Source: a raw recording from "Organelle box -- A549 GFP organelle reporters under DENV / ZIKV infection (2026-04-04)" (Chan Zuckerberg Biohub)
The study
Live human A549 lung adenocarcinoma cells, each well carrying one GFP-tagged organelle marker (seven in all), were imaged every 6 h on a spinning-disk confocal, either uninfected or after dengue or Zika virus was added. The GOLGA2 line has two replicate sets of the three conditions.

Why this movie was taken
It is one of 18 Zika fields for GOLGA2 (wells B3 and B6), from well B3, in a collection made to follow organelles over time with and without virus. It was not chosen for what it shows and may be uneventful. Left: GFP-GOLGA2, a Golgi marker, as a maximum projection that may miss part of the cells' depth, shown reduced in size at gamma 0.7; the brightest parts can saturate. Right: label-free phase, one plane, reconstructed from brightfield. Five frames at 0, 6, 12, 18 and 24 h after the first; filming began a few hours after virus was added, dose not given. 0.352 µm per pixel. No channel reports which cells are infected, and cells can move, divide or detach unseen between frames. No correction for bleaching, drift or focus was added.

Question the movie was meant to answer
Do Golgi appearance and the cells' shape or number change over 24 h in a Zika-exposed well, and how does this compare with uninfected and dengue wells?

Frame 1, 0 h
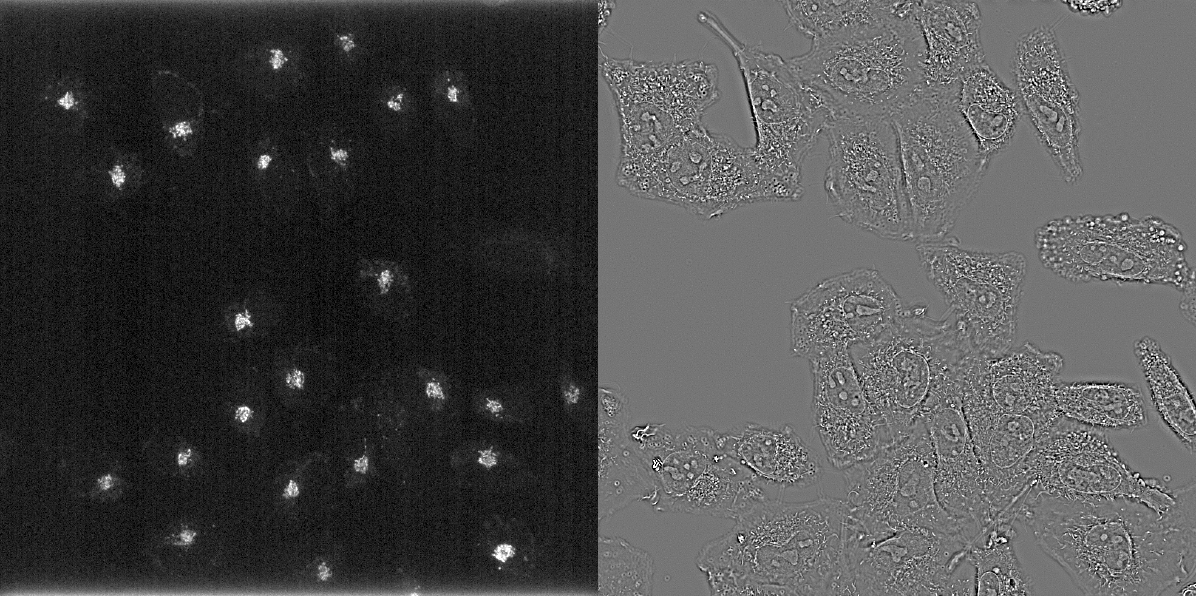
These are A549 lung epithelial cells carrying GFP-tagged GOLGA2 (GM130), a matrix protein on the cis-Golgi that helps tether vesicles arriving from the ER and link stacks into a ribbon. In interphase, dynein draws Golgi membranes along microtubules toward the centrosome, so the ribbon normally sits compactly beside the nucleus. Zika virus is known to replicate on ER membranes, bud into the ER and mature through the Golgi, where furin cleaves prM. The experiment asks whether that load, or the cell's response to it, disperses the Golgi or alters cell shape and number.

A few hours after virus was added, most cells keep this normal organization: each has one tight, knotted GOLGA2 cluster, some with short tubular extensions. The cells are mostly flat and spread in islands with open space between them, and many show clear nuclei and nucleoli.

Two places differ. In the lower island, a flat cell has GOLGA2 only as dim scattered puncta, perhaps a dispersed Golgi, one reassembling after division, or simply weak tag expression, since similarly faint cells occur in uninfected wells of this line. A separate cell with a bleb-studded edge shows only faint haze, possibly from stress or weak tag expression. Neither can be assigned to infection, since no channel reports it and this is the first time point.

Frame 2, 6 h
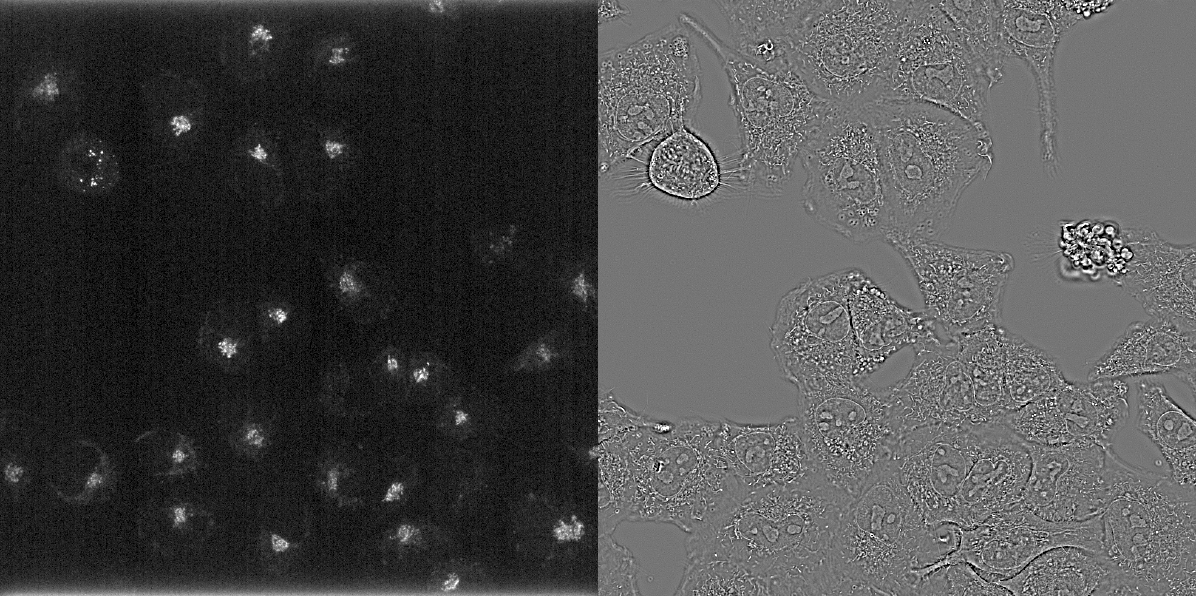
Cells here are now both dividing and dying, while most still hold a compact juxtanuclear Golgi. In the upper left, one cell has rounded up on retraction fibres, and its GOLGA2 is split into bright puncta over a diffuse haze. This fits mitosis, when CDK1 phosphorylates GM130 and so helps importin-alpha displace the tether p115, letting the Golgi vesiculate [PMC6754406]. Rounded cells with the same puncta occur in uninfected wells of this line, so this dispersal need not be viral. Two narrow cells with small Golgi clusters now lie where one cell stood at the island's upper left edge, and another such pair sits further in; both are probably recent daughters.

The bleb-edged cell has collapsed into a knot of blebs with only dim GOLGA2 puncta, probably apoptosis, which supports the earlier stress reading. Its cause is unknown.

Elsewhere the islands have spread into open space, and some Golgi look looser or curve along the nucleus. The cell with scattered puncta cannot be followed confidently. There is no field-wide Golgi dispersal.

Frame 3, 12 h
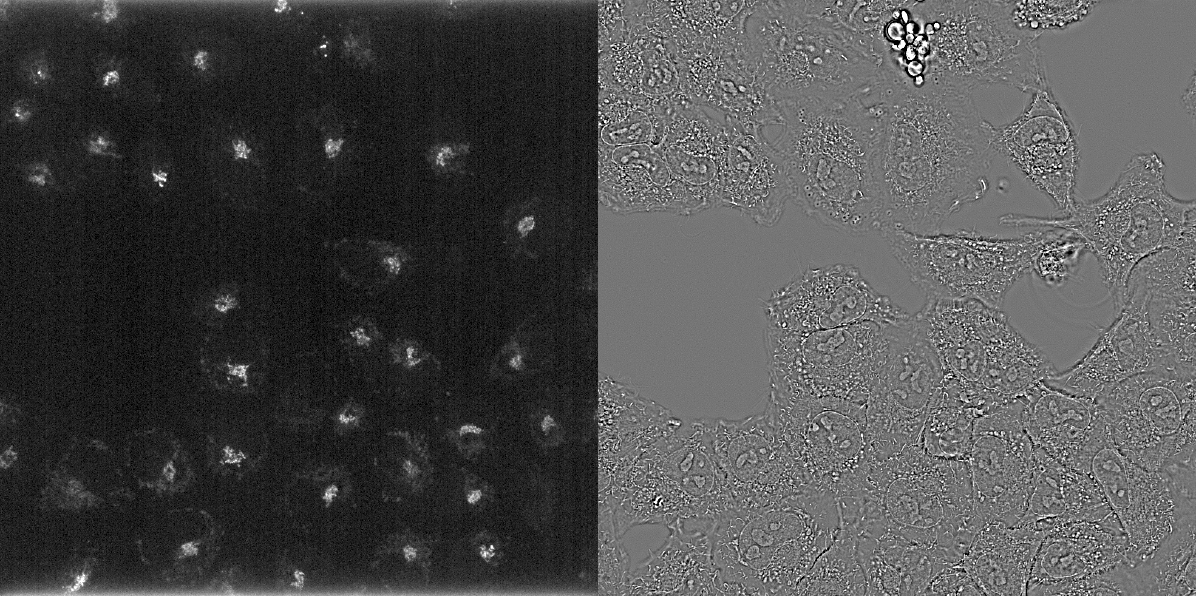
The culture is still growing, and mitosis looks the better explanation for the Golgi dispersal seen at 6 h. The rounded cell is gone. Its place is filled by closely packed, flat cells whose small GOLGA2 clusters are compact, as expected if daughters rebuilt their ribbons at mitotic exit, although migration also contributes and its progeny cannot be traced. The lower island is more crowded, with more Golgi clusters across the field. The presumed daughter pair at its edge has spread and enlarged.

Most cells keep a juxtanuclear Golgi, but several now add a faint GOLGA2 halo or strands curving around the nucleus, and one lower-left cell has mainly a dim, diffuse patch. This could be ribbon loosening, post-mitotic spreading or viral load on ER-to-Golgi traffic; these frames cannot separate them.

Death continues at low level: the earlier blebbed cell has probably shrunk to a remnant, and a cluster of blebs now lies on the upper island. A few bright GOLGA2 puncta coincide with these blebs, so this is probably a cell that died recently with its Golgi in pieces, although it may have drifted there.

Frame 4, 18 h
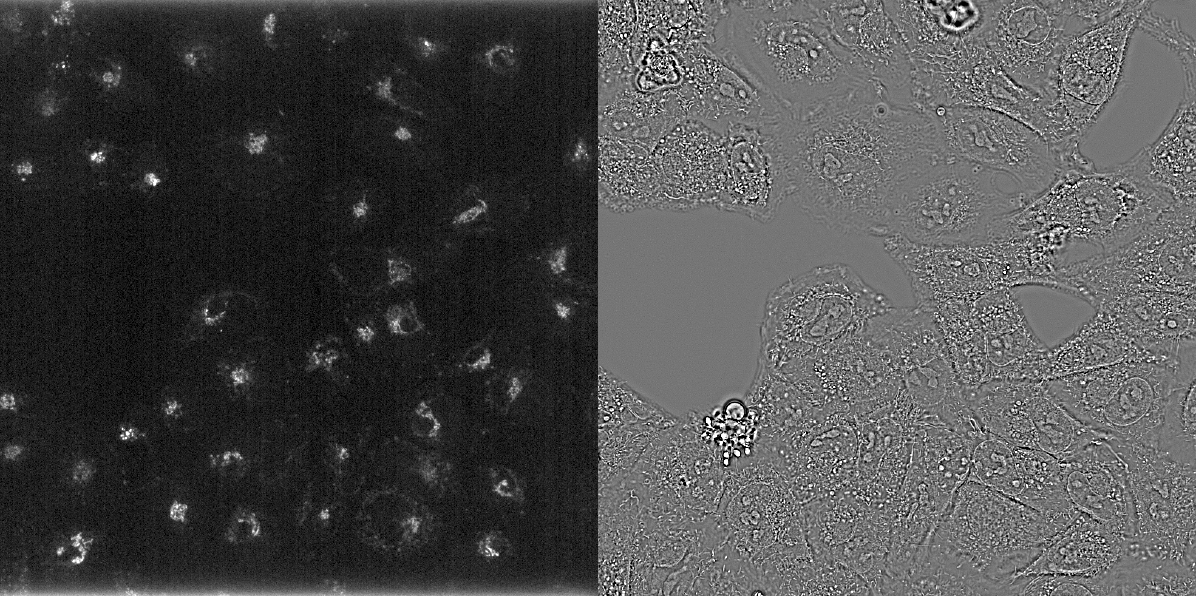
The Golgi ribbon is loosening in a growing share of cells, the clearest organelle change so far. At 12 h most clusters were dense knots, with about a quarter open or broken in outline; now about four in ten are. Several cells, especially in the crowded right and lower islands, carry GOLGA2 as crescents, open rings or separate pieces, while neighbours remain compact. Some rings enclose a dark area about 5 to 7 µm wide, smaller than the nucleus beside it. In other Zika-infected cells the rearranged ER condenses into a zone beside the nucleus, often toroidal, with GM130 dispersed around it or at its core [PMC8699624], and in A549 cells viral replication vesicles gather on one side of the nucleus [PMC13288479]; that fits here, but is a guess. G2 ribbon unlinking, recent division or changed cell shape could also contribute, but two uninfected fields of the same age keep mostly tight Golgi, so ordinary growth alone is a weaker explanation.

The epithelium continues to close up: cells have filled the lower-left gap and narrowed the one at right, through spreading, probably helped by division. Blebbed or shrunken bodies now lie on the upper-left island, along the top and at the lower island's edge, either newly dying cells or drifted remains. There is no widespread rounding or detachment, so any viral effect is not yet broadly lethal.

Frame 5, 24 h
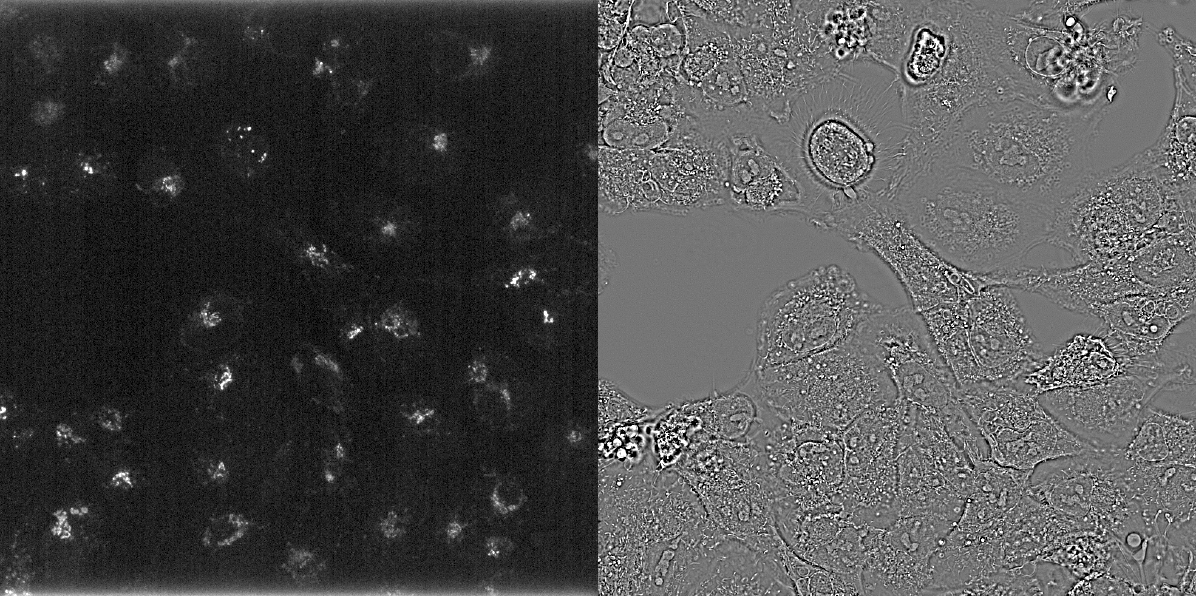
Cell division, cell death and Golgi loosening now run side by side, and closure of the sheet has slowed: open space falls only from about 11% to 9% of the field. One cell in the upper island has rounded on radiating retraction fibres, with GOLGA2 broken into a few bright, separated puncta. Like the 6 h cell, it is probably mitotic, although small blebs at its edge leave early death possible.

Blebbed or shrunken bodies are more conspicuous along the top and at the lower island's left edge. A blebbing mass now lies over the spread cell bordering the upper-right gap, where a nucleus and a fairly compact Golgi are still visible, so it may be that cell starting to die or a dead neighbour resting on it. That gap has not closed further. Another cell near the middle gap has contracted and become granular. This could be viral cytopathic effect, bystander stress or ordinary turnover.

The ribbon remains loosened, in about half of the clusters. Rings are fewer, but crescents persist and many Golgi look more granular, as if ribbons were separating into pieces, and two upper-left cells show only a dim haze. Compact clusters remain common, so this is not field-wide dispersal. An elongated cell now stretches its Golgi along its axis, showing that shape alone can remodel it. Two uninfected fields still hold mostly tight Golgi at this time, while one dengue field has loosened as much as this one, so the change follows virus exposure but is not specific to Zika; infection of individual cells is not reported.

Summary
GOLGA2 (GM130) is a cis-Golgi matrix protein that helps tether vesicles and link stacks into a ribbon, which dynein-driven transport holds near the centrosome. At 0 h nearly every A549 cell carried one compact juxtanuclear cluster. At 6 h one cell had rounded up, with its Golgi split into puncta, probably in mitosis, while a cell already blebbing at 0 h had collapsed. By 12 h packed, flat cells with compact Golgi filled the rounded cell's place, as expected if ribbons reassemble after division. From 12 to 18 h the islands spread and merged, and more Golgi became crescents, rings or separate pieces. At 24 h this looser organization persisted in about half of the clusters beside many compact ones, another cell had rounded, and blebbed bodies were more conspicuous. The epithelium therefore kept growing while some cells died and Golgi ribbons loosened in only part of the population.

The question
The movie answers it partly. Within this well, yes: the share of Golgi clusters with an open or broken outline rises steadily, about 5, 17, 27, 42 and 49% from 0 to 24 h. GOLGA2 clusters rise from roughly 25 to 40, suggesting more cells, although immigration and split ribbons inflate that count. Cells spread and crowd, most strongly from 6 to 18 h, and open space falls from 29% to 9% of the field. Rounded, shrunken or blebbed cells are most evident at 24 h, without mass detachment.

A small comparison with other fields of the dataset points to virus exposure. The open share rises from 20 to 55% and from 0 to 50% in two other Zika fields, one from this well and one from the replicate well, and from 6 to 67% in one dengue field. In uninfected fields from two wells it goes from 5 to 15% and from 46 to 10%, although these cells also grew to fill the field under the same imaging. Crowding or repeated imaging alone is therefore an unlikely cause, and the loosening is not specific to Zika. Blebbed bodies also look fewer in the uninfected fields. These are only one or two fields per well, focus and cell cycle are uncontrolled, and infection is not reported per cell, so no single cell's change can be credited to Zika.

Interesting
1. Some Golgi at 18 h, fewer at 24 h, curve around a dark area about 5 to 7 µm wide, smaller than a nucleus. This could be a viral replication zone, since in astrocytoma cells Zika forms a toroidal zone beside the nucleus with GM130 around it or at its core [PMC8699624], or a normal ribbon seen end-on. The shape is fairly clear, its cause uncertain. Test with NS3 or dsRNA staining plus ER and nuclear markers, in infected and uninfected cells.

2. The blebbing cell at 0 h had almost no visible GOLGA2 cluster before collapsing by 6 h. Golgi breakdown may precede death, since caspases cleave several golgins in other cells [PMC4635215], but low tag expression, also seen in uninfected wells, or a missed depth fits too. Confidence is low, from one cell. Test with a caspase reporter, a second Golgi marker and minute-scale imaging.

3. The rounded cell at 24 h combines separated GOLGA2 puncta with edge blebs. Mitosis is likely, as rounded cells with such puncta also occur in uninfected wells; arrest or death during mitosis is possible. Test with a chromatin reporter, phospho-histone H3 and frequent imaging, comparing mitotic duration with and without virus.

